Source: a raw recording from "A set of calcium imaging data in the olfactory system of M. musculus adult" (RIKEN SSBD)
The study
In vivo two-photon GCaMP imaging of sensory neuron cell bodies, their axon terminals in olfactory bulb glomeruli, and mitral/tufted cells, comparing activity during nasal airflow and during odors at several dilutions.

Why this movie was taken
It is one of a series of trials pairing two odors (guaiacol 1:1000, acetophenone 1:100) with periodic or continuous airflow; some conditions are repeated. This one is acetophenone 1:100 with periodic airflow, one artificial sniff per 0.6 s (odor, dilution and airflow inferred from file labels). The area is olfactory bulb, mitral/tufted cells, inferred to be dendrites in glomeruli; GCaMP variant not recorded. Both panels show the same 509 x 24 µm strip, about 0.66 µm per displayed pixel. Top, gray: fluorescence, lightly smoothed. Bottom: dF/F against the mean of 47-52 s, blurred: black no change, red +30%, yellow +80%, white +150% or more, blue -25%, cyan -50%. There are 207 frames, 0.106 s apart, each the mean of 3 scans, from 47.0 to 68.8 s of a 76 s recording. Odor onset near 54 s is inferred from other sampled trials, not recorded; odor end is unknown. There is no motion or bleaching correction, so tissue shifts can appear as red or blue, and detector offset is not subtracted.

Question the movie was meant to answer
Does mitral/tufted fluorescence change during acetophenone under periodic airflow, where along the strip, when, and does any change follow the sniff rhythm?

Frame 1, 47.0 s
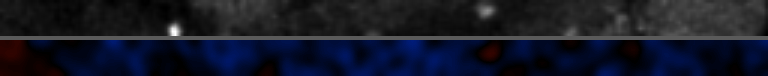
Mitral and tufted cells, the output neurons of the olfactory bulb, are at rest here before the odor is expected. Each typically sends one apical dendrite into a single glomerulus, where its tuft receives glutamate from the axons of sensory neurons that share one odorant receptor. Depolarization and spiking open calcium channels, so GCaMP reports this excitation, smoothed by the sensor's slow decay. Periglomerular and granule cells add inhibition, so an odor can raise calcium in some glomeruli and lower it in others. Nasal airflow itself can drive sensory neurons, partly through their mechanosensitivity, and the trial asks whether acetophenone adds a response on top of the 0.6 s sniff rhythm.

The broad, grainy patches of brighter fluorescence are probably dendritic tufts packed in glomeruli, separated by dimmer tissue; the few compact bright spots could be small cell bodies or thick dendrites cut across. Calcium signal sits slightly below its own pre-odor average along most of the strip, with only small, weak patches above it. This shallow, widespread dip fits a low point in ongoing activity, perhaps between sniffs, but noise or slight tissue movement could also produce it, and one frame cannot show a rhythm.

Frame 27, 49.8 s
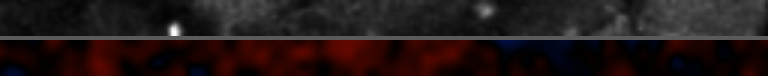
Before the expected odor, mitral/tufted dendrites gain and lose a little calcium at the pace of the artificial sniffs. Calcium averaged along the strip peaks near 47.3, 47.9, 48.5, 49.1 and 49.7 s, about 0.6 s apart, at only 2–4% above its mean, and falls 2–3% below it between. No rise builds up, so this is a baseline rhythm, not an odor response.

Airflow-driven sensory input is the likely drive, exciting many glomeruli together; a matched trial with continuous airflow lacks this rhythm, so it depends on pulsed air rather than on detector noise or heartbeat. The tissue shifts sideways by less than about 0.1 µm, so lateral movement contributes little, but a focus change paced by the air pulses is not excluded. The bright patch at the right end, probably a glomerulus, largely follows the same cycle, rising to about 5% at 49.1 s with the rest of the strip.

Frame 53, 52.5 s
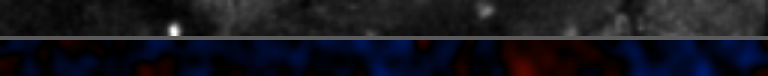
Mitral and tufted cells are still at baseline before the expected odor, and their dendritic calcium keeps rippling with the sniffs, at 50.3, 50.8, 51.5 and 52.1 s, without any region holding a rise. The bright right-end patch, probably one glomerulus's tufts, swings from about 8% below average at 51.1 s to 8% above at 51.6 s; its lows near 51.2 and 52.4 s are 1.2 s apart, or two sniffs.

The regions share this rhythm but not its exact phase. The tissue between the compact spot near the upper edge and the right-end patch runs about 0.05–0.08 s ahead of its neighbours over the pre-odor period, so at 52.5 s it is already slightly raised while most of the strip is low. The phase changes sharply at its left edge, so this is probably a glomerular border, with each glomerulus following its own sensory input and local inhibition. A single detector fluctuation or rigid focus shift would not easily give neighbouring tissue different phases, although movement could still add to the ripple.

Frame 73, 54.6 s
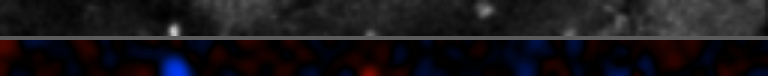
Mitral and tufted cells show no sustained odor response by 54.6 s, just after the estimated onset. Their weak sniff-paced ripple simply continues: strip-wide dendritic calcium peaks at 52.7, 53.3, 53.9 and 54.5 s, by about 2–4%, and falls between, for example at 53.6 and 54.2 s. It is strongest in the glomerulus-like patch right of the left bright spot, which reaches about 9% at 52.7 and 53.9 s with a smaller peak between. Its dendrites may receive stronger airflow-driven input, but a rise that reverses with every sniff cannot be credited to acetophenone.

At 54.6 s the left bright spot dims for a single frame while a faint spot, also at the strip's lower edge, brightens. The surrounding tissue is not measurably displaced sideways, so this brief flicker in two edge structures says nothing about inhibition or excitation; a momentary focus change is possible.

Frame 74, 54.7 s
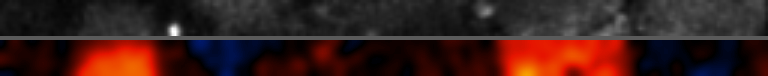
Mitral and tufted cells of two separate glomeruli become excited within about 0.1 s, probably the first acetophenone response. Dendritic calcium jumps to roughly 25–50% above average left of the left bright spot and in the tissue between the upper compact spot and the right-end patch. Both areas were near baseline at 54.6 s. They are about 45–50 and 75–80 µm wide at half height with sharp sides, as expected for tufts confined to glomeruli, though the wider one could hold two. Their shared onset suggests one odor-laden sniff reaching receptors sensitive to acetophenone.

Tissue movement cannot easily brighten two whole patches while their neighbours stay flat; the left spot's dimming has already reversed. The tissue right of that spot and the right-end patch are slightly low, possibly through lateral inhibition, but no more than in earlier baseline swings. Resting brightness was a poor guide to glomeruli, since the left responder was dim before. Whether the rise lasts or follows the sniffs is still open.

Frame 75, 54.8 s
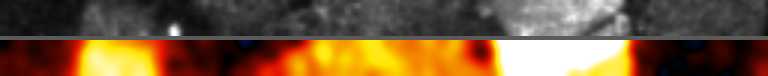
Acetophenone now recruits more mitral and tufted cells, and the two early glomeruli strengthen steeply. Within about 0.1 s, dendritic calcium reaches roughly 80–120% above average in the left responder and at least 150% across most of the right one, where the colour scale saturates. The broad middle region, about 120 µm wide and near baseline at 54.7 s, climbs to roughly 50–80%. It probably spans more than one glomerulus, and its later start fits weaker or slower receptor input, although GCaMP could hide a small earlier rise.

Narrow tissue around the upper compact spot stays much lower between two active areas, as expected for a glomerular border. Within the wide responder, a dark diagonal seam separates a less active lower right corner, supporting my earlier suggestion of two glomeruli, though a vessel could also make the seam.

The right-end patch and the tissue beside the left bright spot are back near average, so their earlier dips now look less like lateral inhibition.

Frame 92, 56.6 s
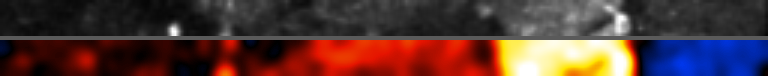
Mitral and tufted cells now respond in pulses that follow the artificial sniffs. Dendritic calcium in the middle region is high at 55.1, 55.7 and 56.3 s, 0.6 s apart, with each peak smaller than the last, from at least 150% to about 80%. The right responder pulses too, peaking about 0.1 s before the middle and dipping to about 75% by 56.5 s before surging again. Each sniff probably renews sensory input, and calcium is cleared between sniffs.

Glomeruli adapt differently: the left responder fades almost to baseline by 56.6 s, with a small pulse near 56.2 s, while the right one still surges to about 145%. Receptor adaptation or local inhibition could explain the fading; odor ending alone would not easily spare the right one. A narrow column right of the left bright spot is recruited late, peaking at 55.7 s.

The right-end patch first rises about 15% at 55.1 s, then sinks in successive troughs to about 20% below average while still rising with each sniff. Lateral inhibition or reduced input could cause this local drop. The middle's strong peak also corrects my idea that its later start meant weaker input.

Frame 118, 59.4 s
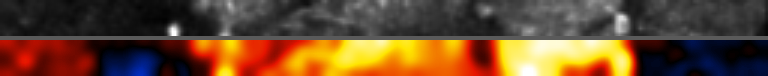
Odor-driven excitation of the mitral and tufted cells keeps pulsing once per sniff almost five seconds after the first response. Dendritic calcium in the middle region peaks at 57.0, 57.5, 58.1, 58.8 and 59.4 s, falling to about 20–30% between, so the low levels near 57.9 and 58.5 s are ordinary troughs. Its peaks shrink from about 75% to 50% and then recover to about 65%, so they do not mark steady adaptation.

The glomeruli differ in timing. At 58.0 s the right responder is near its maximum while the middle is still climbing; at 57.1 s the middle remains raised while the right is falling into its dip. The middle lags by about 0.13 s, perhaps through slower receptor input or local inhibition. A shared focus or detector change cannot easily do this.

The right-end patch returns to baseline with nearly every sniff, at 57.5, 58.1, 58.7 and 59.3 s, and falls nearly 20% below it between, so it remains sniff-driven around a lowered mean.

The left responder, just left of the left bright spot, still pulses weakly but its troughs pass below baseline from about 57.8 s. Excitation there is giving way to suppression, probably from inhibition or lost input.

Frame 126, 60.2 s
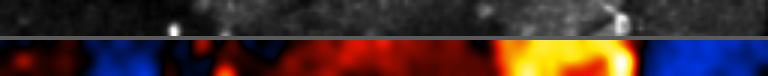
The mitral and tufted cells go through one more sniff-locked pulse. Calcium in the right responder falls to about 60% at 59.6 s, exceeds 150% across most of its area at 59.8 s, drops to about 50% at 60.1 s and is rising again at 60.2 s: two dips about 0.6 s apart. The middle region is still in its trough at 59.7 s as the right one surges, and peaks at 59.9 s, about 0.1 s later. This lag argues against focus or detector changes as the main cause.

The right-end patch comes back to baseline at 59.9 s, then falls to about 18% below by 60.1 s. It rises and falls close behind the excited glomeruli, so sniff-timed input on a lowered mean explains its swing more simply than inhibition triggered by each neighbouring peak. The tissue keeps its lateral position, making sideways movement an unlikely source. The middle ends near 15%. The left responder is about 10% below baseline even though it rose briefly at 59.9 s, so its suppression deepens while the right stays strongly driven.

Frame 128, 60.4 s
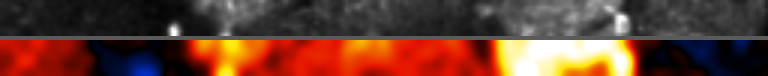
The next artificial sniff drives another pulse of mitral and tufted excitation, reaching the glomeruli in the same order as before. At 60.4 s dendritic calcium in the right responder has already surged to about 135% and beyond, roughly 0.6 s after its last surge, while one frame earlier than its own rise the middle region is still flat near 17%. The middle then climbs to roughly 25–50%, again about 0.1 s behind.

Dendrites right of the left bright spot begin rising with the right responder, before the middle, and reach about 45%, with 70–80% along their brightest column. They therefore probably belong to a separate glomerulus with faster input. The left-end tissue also recovers, to about 23%.

The right-end patch rises from about 17% below average almost to baseline just as its neighbour becomes most active. Shared sniff input explains this recovery best; any lateral inhibition must be delayed or tonic. The left responder's tissue rises only to about 4% below baseline, so its inhibition or loss of input outlasts this upswing.

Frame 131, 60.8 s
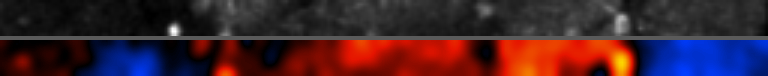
The mitral and tufted cells enter the falling phase of this sniff cycle, with each glomerulus losing calcium on its own schedule. The right responder declines from the start, from about 125% above average to about 35% by 60.8 s, while the middle region holds near 35% until 60.7 s and only then weakens, to about 20%. This later decline again fits the middle's lag. The middle's parts stay close together, about 16% on the left and 21% on the right, with only small brighter patches. Dendrites right of the left bright spot also decay early, to about 6%, matching their faster group.

The right-end patch stays near baseline until 60.6 s, then drops to about 19% below at the next sniff trough. It falls together with the excited glomeruli, so a sniff-driven ripple on steadily reduced activity fits better than a fresh inhibition after its neighbour's peak. The left responder sinks to about 12% below baseline in the same trough.

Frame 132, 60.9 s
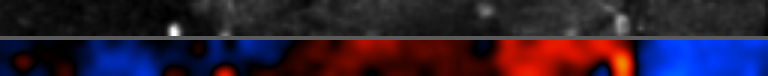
The mitral and tufted cells lose calcium across all the driven glomeruli, and the next pulse has not come. The right responder was already rising at 60.2 s, so a 0.6 s rhythm predicts an upturn by about 60.8 s; instead it falls further, from about 35% to 24%, half the level of its last trough. The odor is probably ending or this sniff delivered less of it, but from this one frame a small timing slip could look the same.

The middle region drops faster, to about 9%, and evenly across its width. Tissue right of the left bright spot slips slightly below baseline, except for a small spot at the lower edge. The left responder reaches about 14% below. The right-end patch is at its lowest so far, about 23% below, so its suppression persists while its neighbour weakens.

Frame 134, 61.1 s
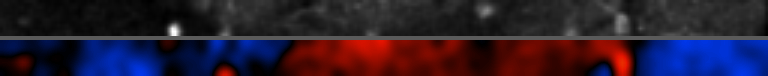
The mitral and tufted cells of neighbouring glomeruli now diverge: the right responder keeps losing excitation while the middle region begins a weak recovery. Dendritic calcium in the right responder falls from about 24% above average to 15% at 61.0 s and 10% at 61.1 s, although a pulse was due to peak near 61.0 s. The middle bottoms near 5% at 61.0 s, then climbs to about 14% across most of its width, within a frame of when its rhythm predicts.

An upturn on schedule in the middle makes the small timing slip I suggested at 60.9 s less likely. The right glomerulus has probably lost its strong odor drive, through odor ending, receptor adaptation or inhibition; the middle's rise could be airflow-driven or its last odor pulse, though it is small.

The right-end patch stays about 20% below average, so its suppression outlasts its neighbour's activity, and the left responder is about 15% below. The compact structure still about 25–30% high at the right responder's edge may be a cell body or thick dendrite clearing calcium more slowly than the tuft; a slight local shift remains possible there.

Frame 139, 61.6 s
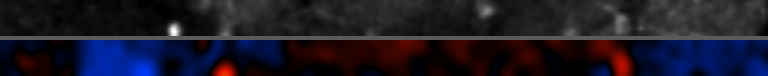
The mitral and tufted cells are settling back toward rest, with one last weak pulse in the middle region. Its dendritic calcium holds near 15% above average from 61.1 to 61.4 s, then falls to about 3% by 61.6 s, about 0.6 s after its last trough. This makes the rise more likely a weak sniff-driven pulse than a random baseline fluctuation. The right responder fades to near baseline without a pulse, consistent with lost odor drive.

The right-end patch recovers at about 61.3 s to roughly 10% below average and does not plunge again by 61.6 s. Release from inhibition would explain this, as would returning input. The left responder's tissue behaves differently: it stays about 16–18% low, so excitation there has given way to a suppression that outlasts its neighbours' odor response.

The compact structure at the right responder's edge stays about 15–30% high after the tuft has emptied, falling and rising a little; it may be a cell body or thick dendrite clearing calcium slowly.

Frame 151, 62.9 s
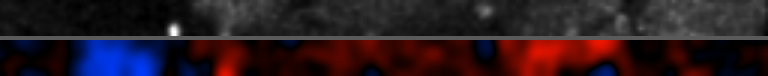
The mitral and tufted cells of the right responder become excited again in two weak pulses. Dendritic calcium there is near baseline at 62.0 s, rises to about 15% above average at 62.2 s, falls back by 62.5 s and reaches about 17% at 62.9 s. Both peaks fall where the earlier pulse rhythm predicts, so airflow, perhaps carrying residual odor, is probably driving this glomerulus again. My "lost odor drive" was therefore at most a loss of strong drive; recovery from adaptation or inhibition could also contribute. The middle rises only to about 4–7% at these times.

The right-end patch returns to baseline at 62.5 s, dips about 9% by 62.7 s and recovers as its neighbour peaks at 62.9 s, so immediate inhibition from that neighbour is unlikely. The left responder's tissue stays about 17–20% low without pulsing, suggesting sustained inhibition or lost input.

The right compact structure peaks between the responder's pulses, near 62.6 s, and the spot beside it rises and falls with it. Changes in the same direction do not suit a sideways shift, so the structure may follow its own phase of the sniff.

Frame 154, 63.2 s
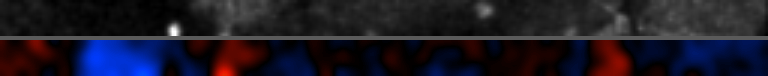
The mitral and tufted cells complete another weak pulse. Dendritic calcium in the right responder falls from about 17% above average to 10% at 63.0 s and near baseline by 63.2 s. The middle holds only about 7% at 62.9 and 63.0 s before falling, so it empties slightly later, but a difference this small cannot show that the odor-period lag persists. Airflow or residual odor probably drives both.

The right-end patch slips to about 5% below average as its neighbour fades, about 0.6 s, or one sniff, after its last dip. Shared loss of sniff input fits this best, though delayed inhibition is not excluded. The left responder's tissue stays about 20% low throughout, still without pulsing.

Dendrites beside the left bright spot remain about 13–16% high along their brightest column. The right compact structure and the spot beside it rise together at 63.1 s while the responder falls, again out of step with it.

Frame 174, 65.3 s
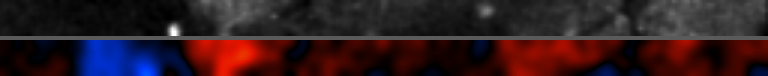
The mitral and tufted cells remain weakly active, and several glomeruli rise together with each sniff. Pooled calcium right of the left bright spot, in the right responder and in the right-end patch peaks at 63.5, 64.2, 64.7 and 65.4 s, about 0.6 s apart. Dendrites right of the left bright spot reach about 20% at 64.2 s, fade to 5% by 65.0 s and return to 20% at 65.3 s, with 30% along their brightest column. The right responder reaches about 15% and the middle only about 5%. The spacing repeats the pre-odor ripple, so airflow is probably the drive, with residual odor possible.

The right-end patch rises to about 8–11% above average with these pulses. Its suppression has lifted, although it still dips about 4% at 65.0 s; that shared timing favours common sniff input over inhibition for its current swings.

The left responder's tissue stays about 16–20% low without a ripple, so its inhibition or lost input is much longer-lasting. The right compact structure and the spot beside it pulse together about 0.2 s after the responder, which suits a delayed response better than sideways movement.

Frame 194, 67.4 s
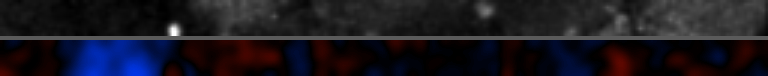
The mitral and tufted cells keep a weak sniff-paced ripple and are at one of its troughs at 67.4 s. Dendritic calcium right of the left bright spot falls from about 20% above average to 10% at 65.6 s, then peaks at about 16% near 66.0, 66.6 and 67.1 s, with dips between, before dropping to about 4%. The right responder reaches about 13% at 66.4 s and the middle at most about 6%. Airflow-driven input explains this spacing, though a focus change paced by the air pulses could add to it.

The right compact structure still rises out of step with the right responder. The brain does not shift sideways measurably over these seconds, so movement is a weak explanation for the swings.

The right-end patch now swings mostly above baseline, up to about 15% near 66.5 s, no longer suppressed. The left responder's tissue stays about 16–20% low without recovery or ripple. Its neighbours have not sunk, and it does not sink this way after guaiacol in matched trials, so bleaching or general drift is unlikely; sustained inhibition or lost input remains.

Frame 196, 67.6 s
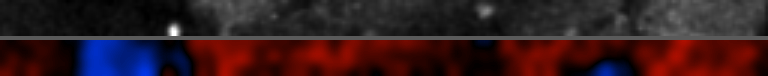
The mitral and tufted cells swing upward together within about 0.2 s, the next rise after the trough at 67.4 s. Dendritic calcium right of the left bright spot, in the middle region and in the right responder begins rising by 67.5 s and reaches about 10% above average by 67.6 s, with 13–18% in the brightest parts. The right-end patch is still near baseline at 67.5 s, then reaches about 14% within one frame. The rise comes one sniff after the last peak near 67.1 s, so airflow-driven input is probably exciting many glomeruli again.

The middle shows no lag behind the right responder, unlike in the odor-driven pulses. The right compact structure dims as the responder rises, repeating the out-of-step cycle it has shown since the odor response ended; the right-end patch's delay also argues against one uniform focus shift.

The left responder's tissue stays about 15–17% low, hardly touched by this rise.

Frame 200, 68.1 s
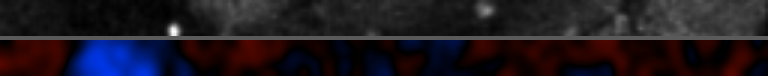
The mitral and tufted cells lose their weak shared excitation over about 0.4 s, completing a swing whose lows, at 67.4 and 68.1 s, are about 0.65 s apart, close to one sniff. Dendritic calcium in the right responder and right-end patch peaks at roughly 14–16% above average near 67.8 s, then sinks to about 3% by 68.1 s. It continues the regular series of pulses seen over the preceding seconds, so an airflow-driven pulse is the likely cause.

The middle region peaks first, at about 9%, and is near baseline by 67.9 s, while the right responder is still about 11% up and dendrites right of the left bright spot hold until 68.0 s. In this cycle the middle leads instead of lagging, but so small a pulse cannot define its timing; at least the odor-period lag is no longer evident.

The right compact structure brightens again, at about 67.9 s, as the middle and right responder fade. The left responder's tissue remains about 15–18% low, still without clear pulsing.

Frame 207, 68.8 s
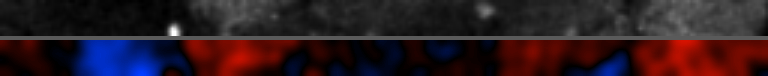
The mitral and tufted cells end the recording with a weak ripple at the sniff rate, far below the odor pulses. Dendritic calcium right of the left bright spot climbs from about 5% above average at 68.1 s to 17% at 68.3–68.4 s, falls to about 6% at 68.6 s and is near 14% again by 68.8 s. The right-end patch follows a similar course and ends near 16%, its odor-period suppression gone. Lows at 67.4, 68.1 and 68.6 s average about 0.6 s apart, in line with airflow-driven input; movement at the sniff rate could mimic part of it, but no sideways shift is measurable.

The right responder weakens while those two areas peak at 68.4 s, and the middle stays near baseline, so a shared detector change is unlikely. The spot beside the right compact structure is low again at 68.8 s, part of that structure's out-of-step cycle.

The left responder's tissue stays about 16–17% low without pulsing. It had rippled with the sniffs before the odor, so it has lost its airflow-driven activity as well as its resting calcium.

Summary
Mitral and tufted cells receive glutamate from sensory neuron axons in glomeruli, under local inhibition; GCaMP reports the resulting calcium. From 47.0 to 54.6 s their probable glomerular tufts rippled by about 3–5% with each 0.6 s sniff. At 54.7 s a left and a right responder rose abruptly, followed by the middle region at 54.8 s, when most of the right responder exceeded 150%. The middle and right regions then pulsed about ten times, once per sniff, until about 60.8 s, when strong pulses stopped, probably because the odor ended. The left responder faded by 56.6 s, its troughs passed below baseline from about 57.8 s, and it stayed 15–20% low to the end: one probable glomerulus went from excitation to lasting suppression. The right-end patch rose briefly, then swung between baseline and about 20% below with each sniff, recovering from about 62.5 s. A weak sniff-paced ripple persisted elsewhere to 68.8 s.

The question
The movie largely answers it. Fluorescence clearly changes, and where and when are clear: left and right responders at 54.7 s, the middle at 54.8 s, strong activity until about 60.8 s, and a fall in the right-end patch. Activity follows the sniffs during the response, with right-responder peaks every 0.61 s from 55.0 to 60.4 s, and weakly before and after it. A matched trial with continuous airflow lacks the ripple before and after odor, so it depends on pulsed air. No sideways movement above about 0.1 µm is seen, and regional phase differences argue against one focus or detector change, though sniff-paced focus change could add to the small ripple. Acetophenone is the probable cause of the large response: a repeat trial gives the same pattern and guaiacol a different one. Odor timing is inferred and no odor-free trial was seen.

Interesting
1. The left responder reaches about 80–120% at 54.8 s, then stays 15–20% low and loses its sniff ripple (about 4% before odor, under 1% after). This repeats in two other acetophenone trials but in neither guaiacol trial, so drift or bleaching is unlikely. Lost sensory input, lasting inhibition or after-hyperpolarization could explain it. In other work, suppressed mitral/tufted calcium usually came with suppressed glutamate input (PMC8059884), which favours lost input. Sensory-axon or glutamate imaging and local GABA-receptor block would test it.

2. The middle trails the right responder by about 0.13 s during odor, in this trial and two other acetophenone trials; the right already leads by about 0.06 s before odor, and no lag is resolved afterwards. Glomeruli may encode odor by sniff phase. Confidence in the lag is good, in its use low. Unaveraged scans with recorded airflow, across concentrations, would test it.

3. The right-end patch is suppressed on average yet rises with the excited glomeruli on each sniff. With acetophenone in continuous airflow its mean is lower still (about 19% below, against 9% here). Sniff-driven excitation on tonic suppression fits better than inhibition after each neighbouring pulse; confidence is moderate. Silencing periglomerular interneurons while imaging sensory input would test it.

